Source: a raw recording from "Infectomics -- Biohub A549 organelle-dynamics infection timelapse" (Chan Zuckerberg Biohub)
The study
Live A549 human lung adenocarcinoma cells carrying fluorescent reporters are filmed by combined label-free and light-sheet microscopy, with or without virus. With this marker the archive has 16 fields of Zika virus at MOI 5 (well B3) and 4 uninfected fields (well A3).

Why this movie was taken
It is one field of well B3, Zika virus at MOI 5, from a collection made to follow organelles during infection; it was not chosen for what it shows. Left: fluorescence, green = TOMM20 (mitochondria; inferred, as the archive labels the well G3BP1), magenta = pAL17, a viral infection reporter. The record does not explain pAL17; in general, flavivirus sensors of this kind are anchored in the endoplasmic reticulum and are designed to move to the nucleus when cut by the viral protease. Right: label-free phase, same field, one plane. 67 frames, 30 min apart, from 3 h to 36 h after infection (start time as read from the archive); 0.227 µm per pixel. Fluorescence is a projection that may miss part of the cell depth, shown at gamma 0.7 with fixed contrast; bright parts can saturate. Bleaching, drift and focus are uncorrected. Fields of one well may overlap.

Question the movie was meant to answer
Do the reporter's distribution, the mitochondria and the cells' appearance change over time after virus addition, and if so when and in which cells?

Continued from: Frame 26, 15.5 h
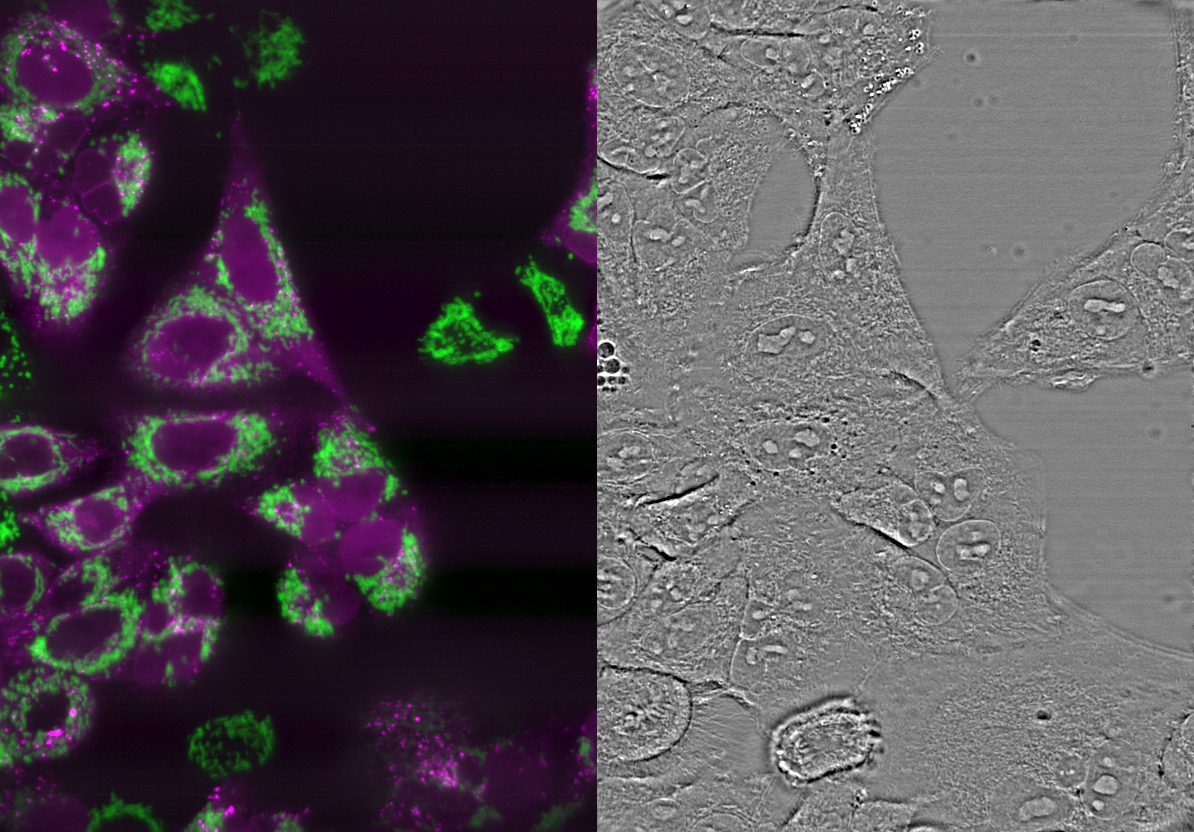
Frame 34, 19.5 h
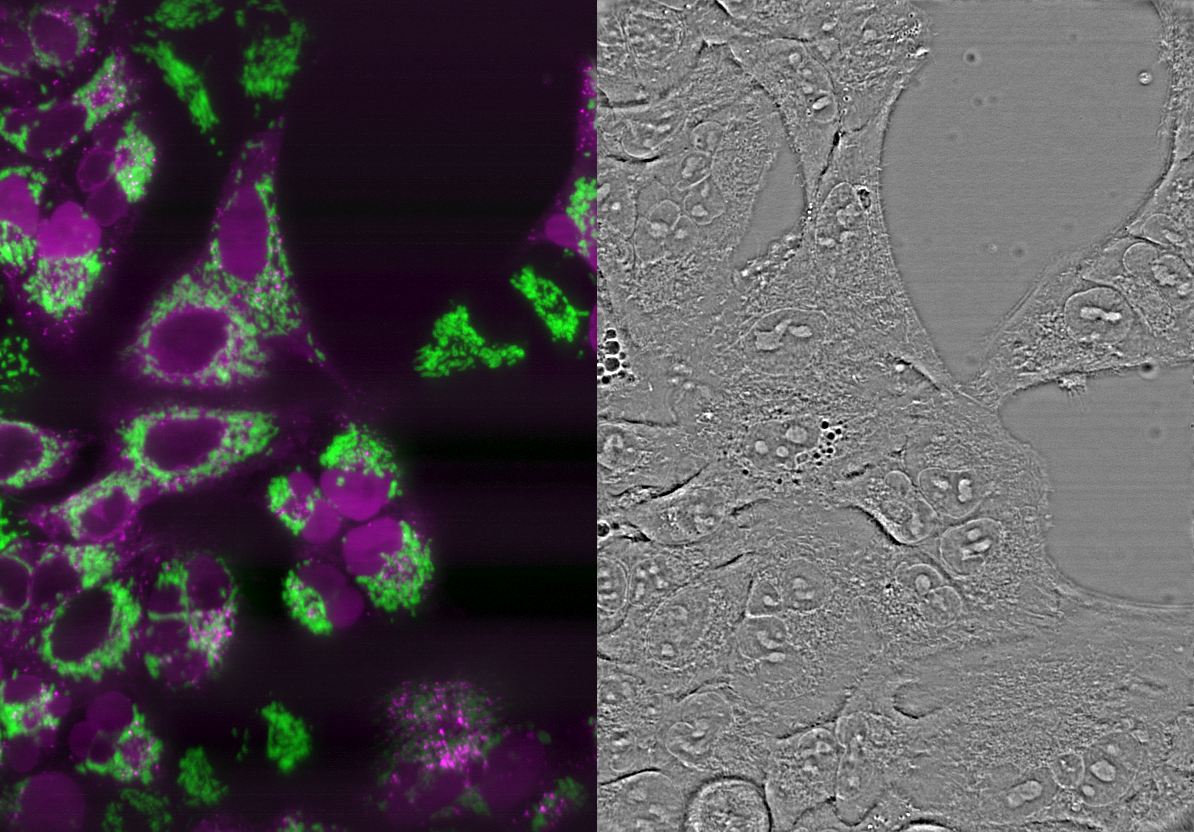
Nuclear transfer of pAL17 is now plain in several cells and spreading to others. In the right-hand pair, nuclei reach about three times the cytoplasmic level by 19.5 h as the cytoplasm keeps dimming. In the upper-left pair, the likely daughters of the 7.5 h mitosis, nuclear signal has roughly doubled since 13 h and passes the cytoplasm near 16 h, so these cells divided first and changed later. The elongated cell reaches about 1.4. Nuclear gain with cytoplasmic loss favours cleavage over a merely thicker nucleus. The central pair and a large lower-left nucleus stay dimmer than their cytoplasm.

Proliferation continues. In the cell lacking visible pAL17, a furrow separates two round daughters at 16 h; they flatten by 17 h, and their TOMM20-marked mitochondria condense into two wedges by 18 h. Its left-hand neighbour also divides, and smooth pAL17 areas return by 17 h, one of them lobed by 19.5 h. An upper-left cell is round at 17-18 h and flat by 19 h; another, at the lower edge, rounds up by 19 h.

The lower central cell's granules enlarge into ringed vesicles beside its nucleus from about 17.5 h. They could be lipid droplets or vacuoles; its mitochondria persist and its nucleus gains no reporter.

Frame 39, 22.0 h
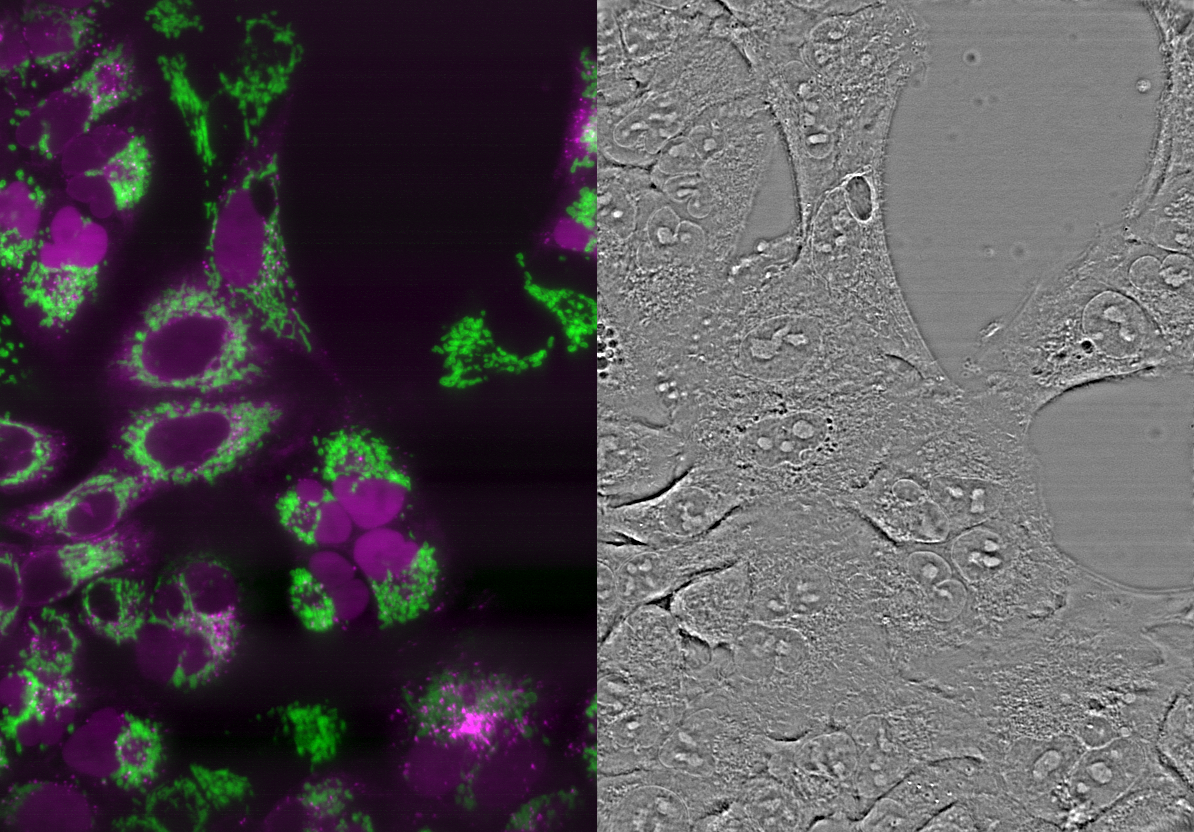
Reporter transfer deepens in the cells that began early and starts in another lineage. In the right-hand pair, nuclear pAL17 exceeds the cytoplasm more than fourfold from 20.5 h. At the lower left, a daughter of the 16 h division passes parity near 21.5 h. The central pair stays dim, so neighbours given the same virus are out of step.

In the lower-right cell, scattered pAL17 puncta gather from 20 h into a bright cluster beside its nuclei, which persists to 22 h. This could be aggregates or lysosomes moving along microtubules. Zika also gathers ER into perinuclear replication compartments in other cells from about 16 h (PMC10754076), but this cell shows no clear nuclear rise, so the cluster alone is not evidence of infection.

In the elongated cell, small vesicles beside the nucleus become one large vacuole by 21.5 h, probably by fusion, excluding both pAL17 and TOMM20. Endosomal or macropinocytic swelling is possible; one vacuole is not diagnostic of Zika. The lower central cell's vesicles become smaller and more scattered.

The lower-edge round cell divides at 20.5 h. The large lower-left cell retracts at 21 h and elongates with blebs at 21.5 h; two mitochondrial rings by 22 h are its daughters.

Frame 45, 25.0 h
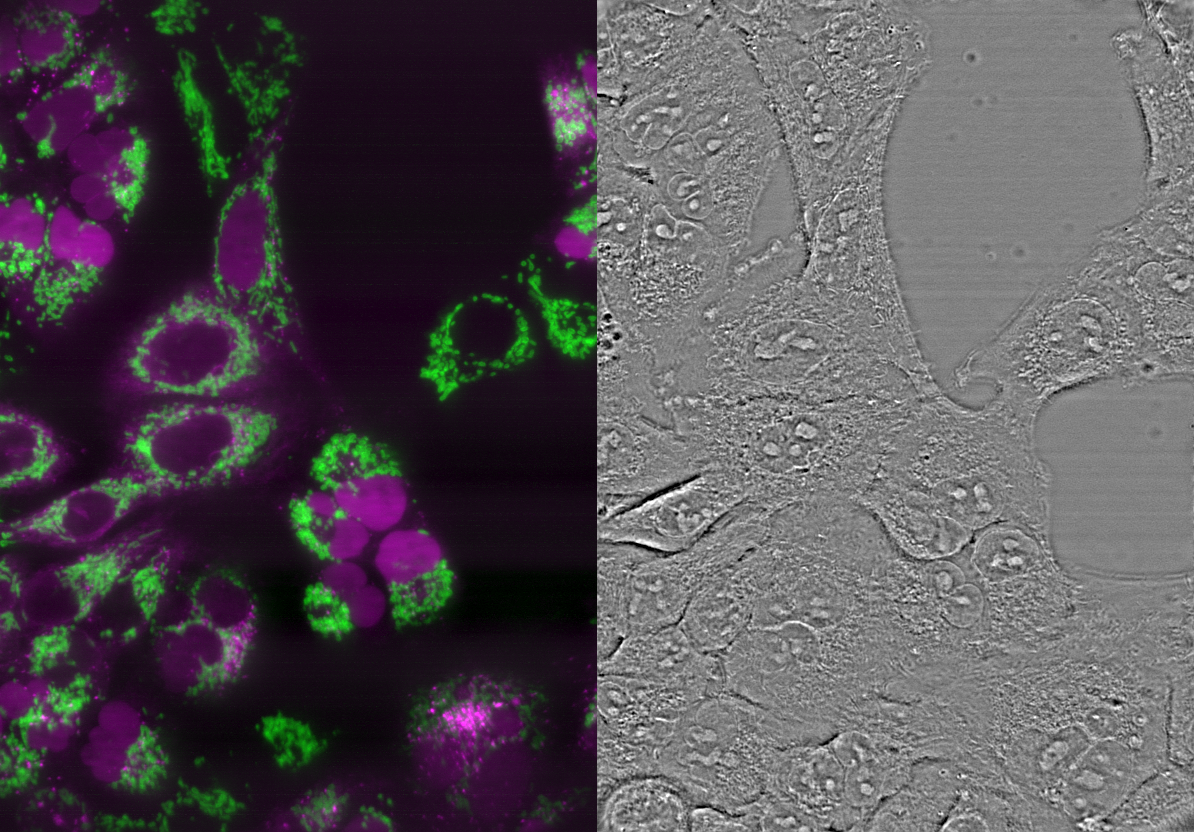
Reporter transfer keeps advancing while the vacuoles prove transient. By 24-25.5 h nuclear pAL17 is about three times the cytoplasmic level in the upper-left pair and over twice it in the lower-left daughter. An upper-island nucleus passes parity only near 24 h. The right-hand pair's nuclei also brighten further, to the strongest signal so far. Staggered onsets of this kind would follow if virus uptake or replication differed between cells; protease cleavage is now the simplest explanation, although nothing here reports the viral protein directly.

The elongated cell's large vacuole collapses by 22.5 h and is gone by about 23.5 h, with nucleus and mitochondria intact. This reversibility fits endosomal or macropinocytic swelling rather than progressive Zika vacuolation. The lower central cell also loses most of its visible vesicles. The lower-right cell has perinuclear vacuoles from 22.5 to 24.5 h, gone at 25 h, yet its pAL17 cluster persists.

In the bridging cell lacking visible pAL17, TOMM20-marked mitochondria open from a clump and tail into a ring around the nucleus, probably as it spreads. At the lower-left edge, another cell loses its nuclear pAL17 disc by 24 h and rounds, so it is probably entering mitosis.

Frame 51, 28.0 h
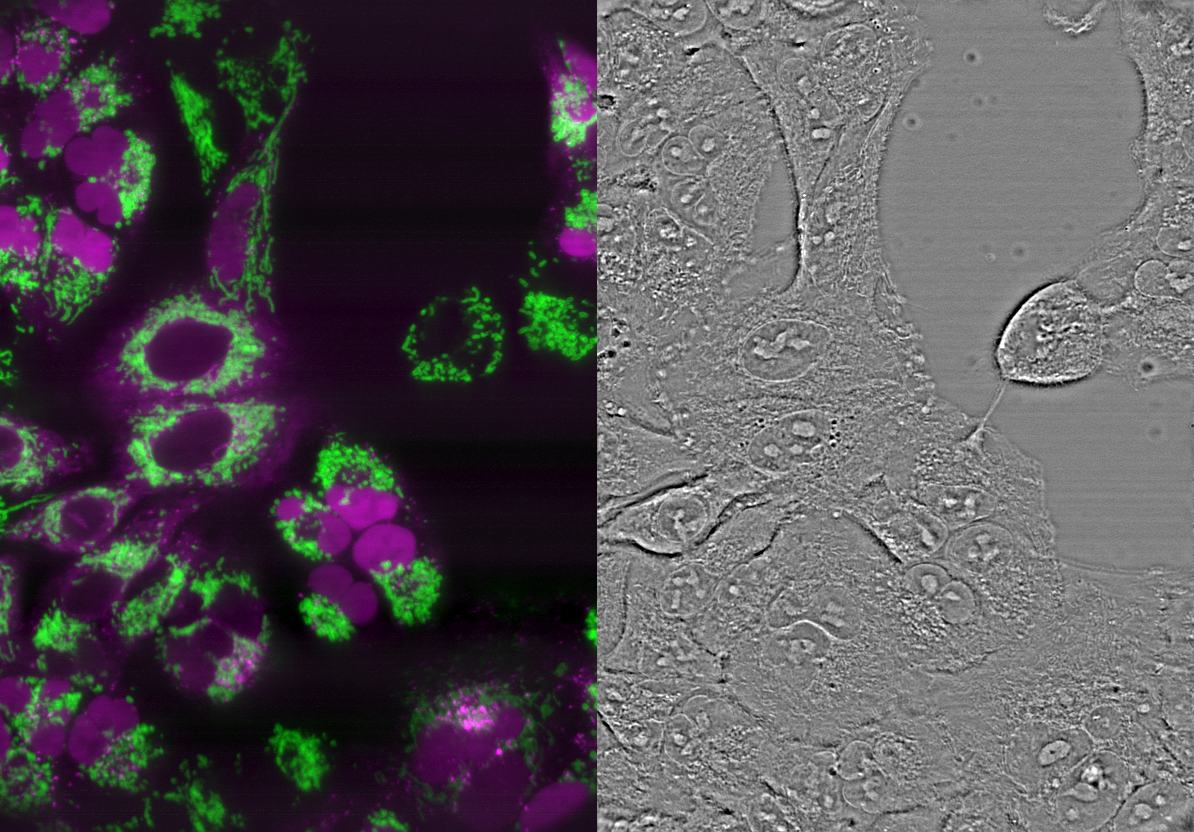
The bridging cell lacking visible pAL17 lets go of the main island and is probably entering mitosis. Its bridge narrows by 27 h, is a thin strand at 27.5 h, and by 28 h is a fine tether to a thick, teardrop-shaped cell. The nuclear outline, clear at 27 h, disappears in phase, and TOMM20-marked mitochondria change from a joined ring to separate short pieces, the sequence seen in earlier dividing cells. Motile retraction alone would spare the nucleus; early injury is less likely without blebbing.

At the lower-left edge, the cell that rounded near 24 h blebs at 27 h and is two round bodies by 27.5 h, so it divided after about three hours rounded.

In the right-hand pair, nuclear pAL17 levels off at a high plateau with little left in the cytoplasm. The later cells are still catching up, with an upper-island nucleus now about twice its cytoplasm. The pair's uppermost nucleus becomes notched beside its mitochondrial mass. Perinuclear viral ER could press on it, but other nuclei here were lobed straight after mitosis, before any reporter rise, so a notch does not mark infection.

The central cells keep dim nuclei and intact mitochondrial rings, and the lower-right pAL17 cluster persists.

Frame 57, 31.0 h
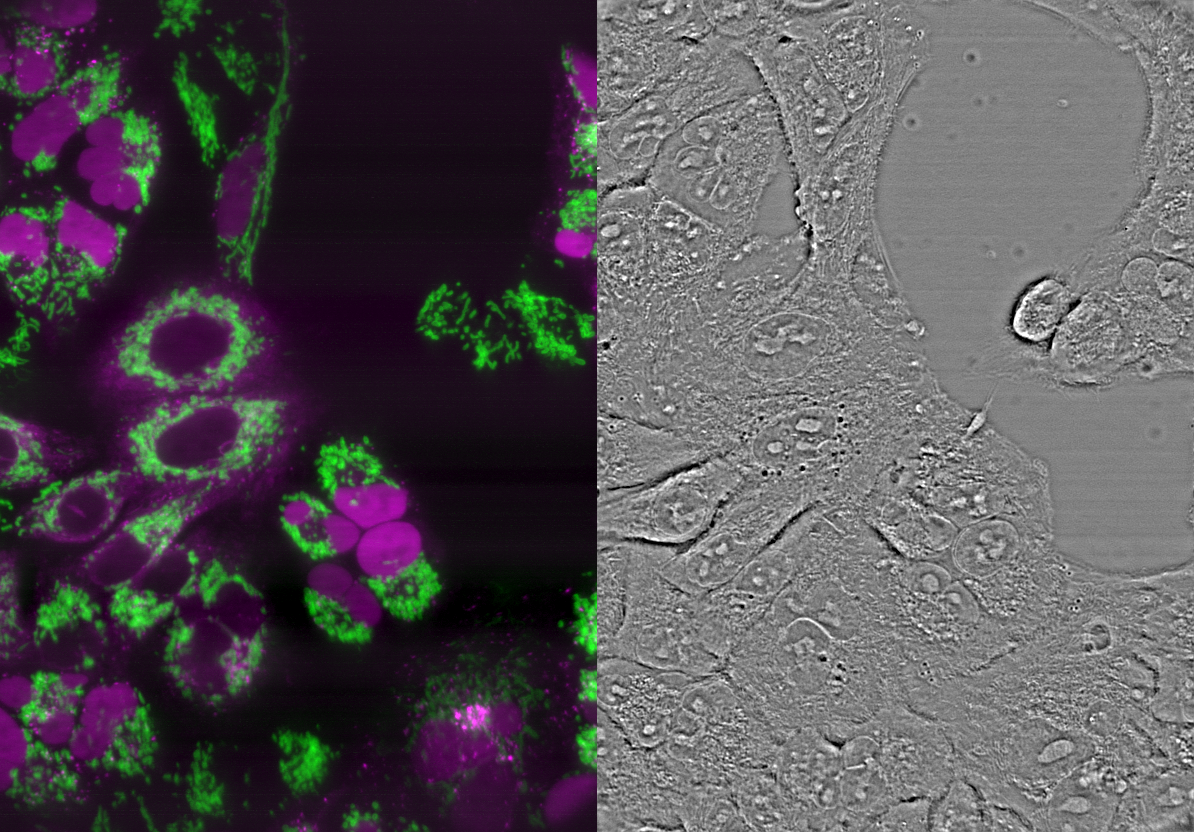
The bridging cell lacking visible pAL17 divides. It is nearly a sphere by 28.5 h, and by 29.5 h a straight band, probably the metaphase plate, crosses it in phase inside an open ring of short TOMM20-marked mitochondria. At 30.5 h it is two blebbing lobes with separate mitochondrial clusters, and at 31 h one daughter is still round while the other flattens against its neighbour. The tether to the main island was probably a retraction fibre; only a short spike remains. Without pAL17, this cell's infection status stays unknown.

Elsewhere the nuclear shift keeps spreading. Nuclear pAL17 is now about 2.5 times the cytoplasmic level in the upper-island nucleus and 3.5 times in the lower-left daughter, while the right-hand pair stays on its plateau. The elongated cell is different: both pools dim, but the cytoplasm dims faster, so its remaining reporter is mostly nuclear. The two central cells keep dim nuclei and intact mitochondrial rings.

The lower central cell again gathers small dark granules around its nucleus, its second wave; lipid droplets or vesicles are possible. The lower-right pAL17 cluster persists, though TOMM20 around it looks dimmer, possibly through focus.

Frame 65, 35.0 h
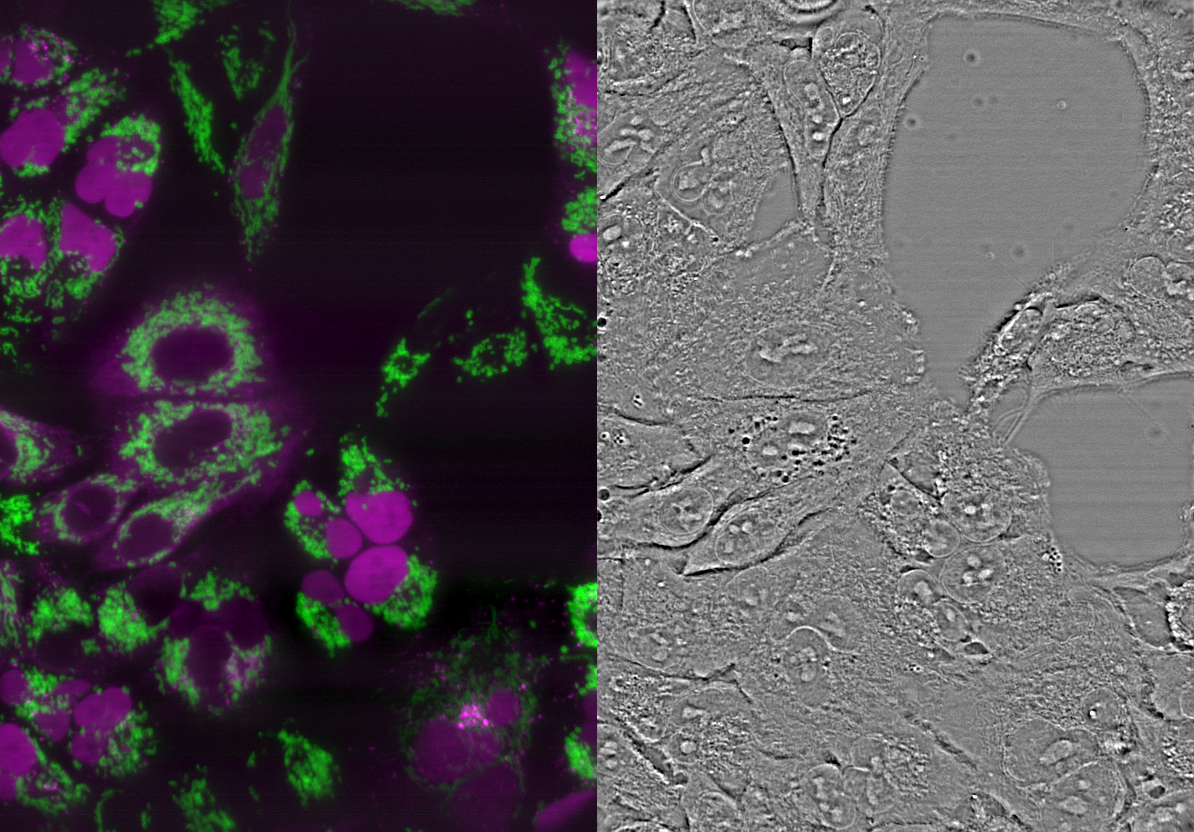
The cells with nuclear pAL17 begin to change shape while the dim ones do not. Smooth gaps open between the right-hand cluster's cells, the first by 32.5 h and several by 35 h, suggesting partial retraction or vacuoles, and the TOMM20-covered area beside the pair shrinks by roughly a fifth from 31 to 35 h. The upper central cell's mitochondrial ring keeps its area, so this is probably local contraction rather than field-wide fading, though focus may contribute. Their nuclear pAL17 stays high, and the upper-island and lower-left nuclei have reached three to four times their cytoplasm.

The lower central cell builds up vesicles or droplets instead. They multiply by 32.5-33 h and grow, clustering on both sides of the nucleus by 35 h. Dark in phase while nucleoli are bright, they may be fluid-filled endosomal vacuoles, although lipid droplets cannot be excluded. Its nuclear pAL17 does not rise, its mitochondrial ring persists, and uninfected A549 cells can gather similar vesicles, so infection is not needed to explain them.

The two daughters lacking visible pAL17 flatten by 32.5 h; one elongates and renews contact with the main island. In the slender cell below the central pair, mitochondria open from a one-sided mass into a ring by 34.5-35 h.

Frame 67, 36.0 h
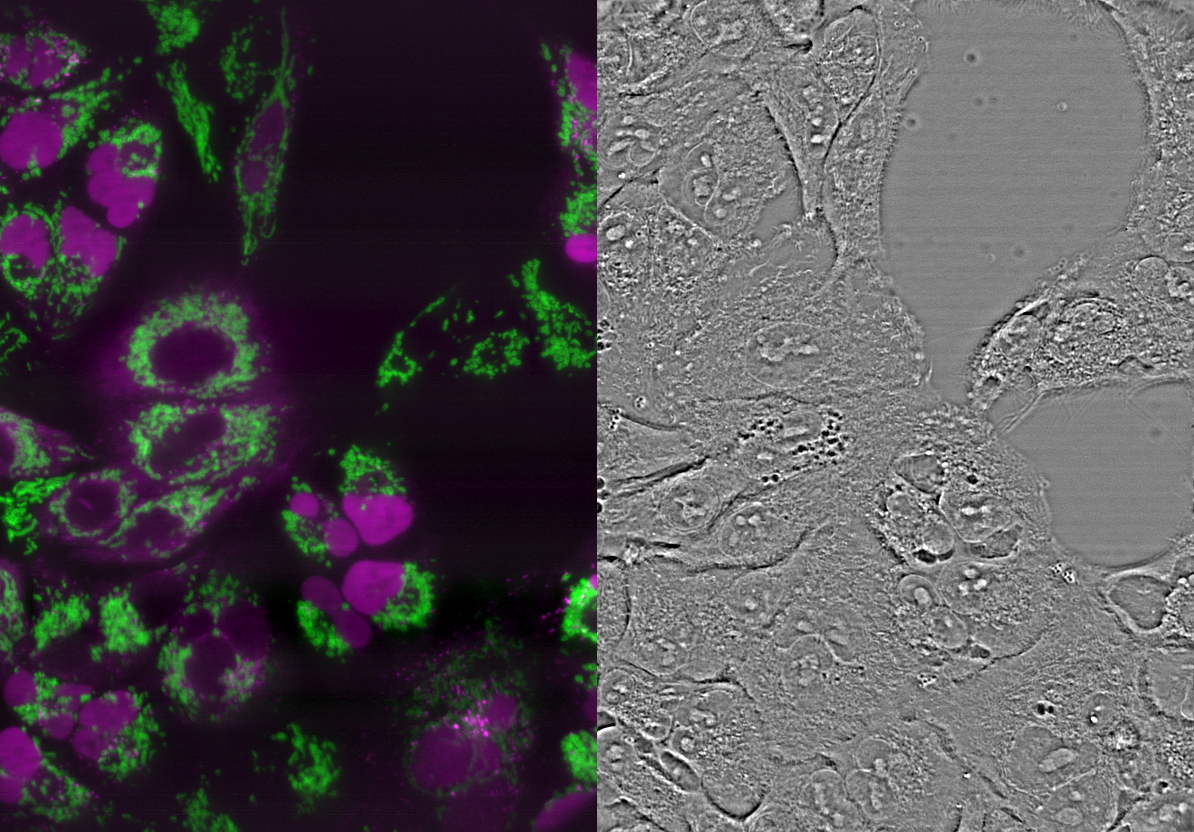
The right-hand cluster contracts further. Smooth gaps or vacuole-like spaces now outline its cells in phase, and the TOMM20-covered area beside the pair is about 40-50% below its 28 h level, without dispersal of the remaining mass. Retraction, early injury or a shift out of focus could each explain this, but the change is concentrated in cells with strongly nuclear pAL17.

The lower central cell reorganises its vesicles rather than clearing them. They lie around the nucleus at 35 h but mostly crowd at its right end by 36 h, as the cell narrows and mitochondria move beneath a smaller-looking nuclear area. Cytoskeletal transport or squeezing by neighbours could explain this; nuclear pAL17 does not rise. The lower-right pAL17 cluster loosens into more separate puncta, though focus may contribute.

By 36 h, then, the clearest change is a lasting, cell-by-cell transfer of reporter from cytoplasm to nucleus, which mitosis and shape do not explain: it happens in cells not seen to divide, and the cytoplasm empties as the nucleus fills. Viral protease cleavage is the likely cause. The dim central cells are probably uninfected or far behind, and cells lacking visible pAL17 cannot be judged; viral staining would decide.

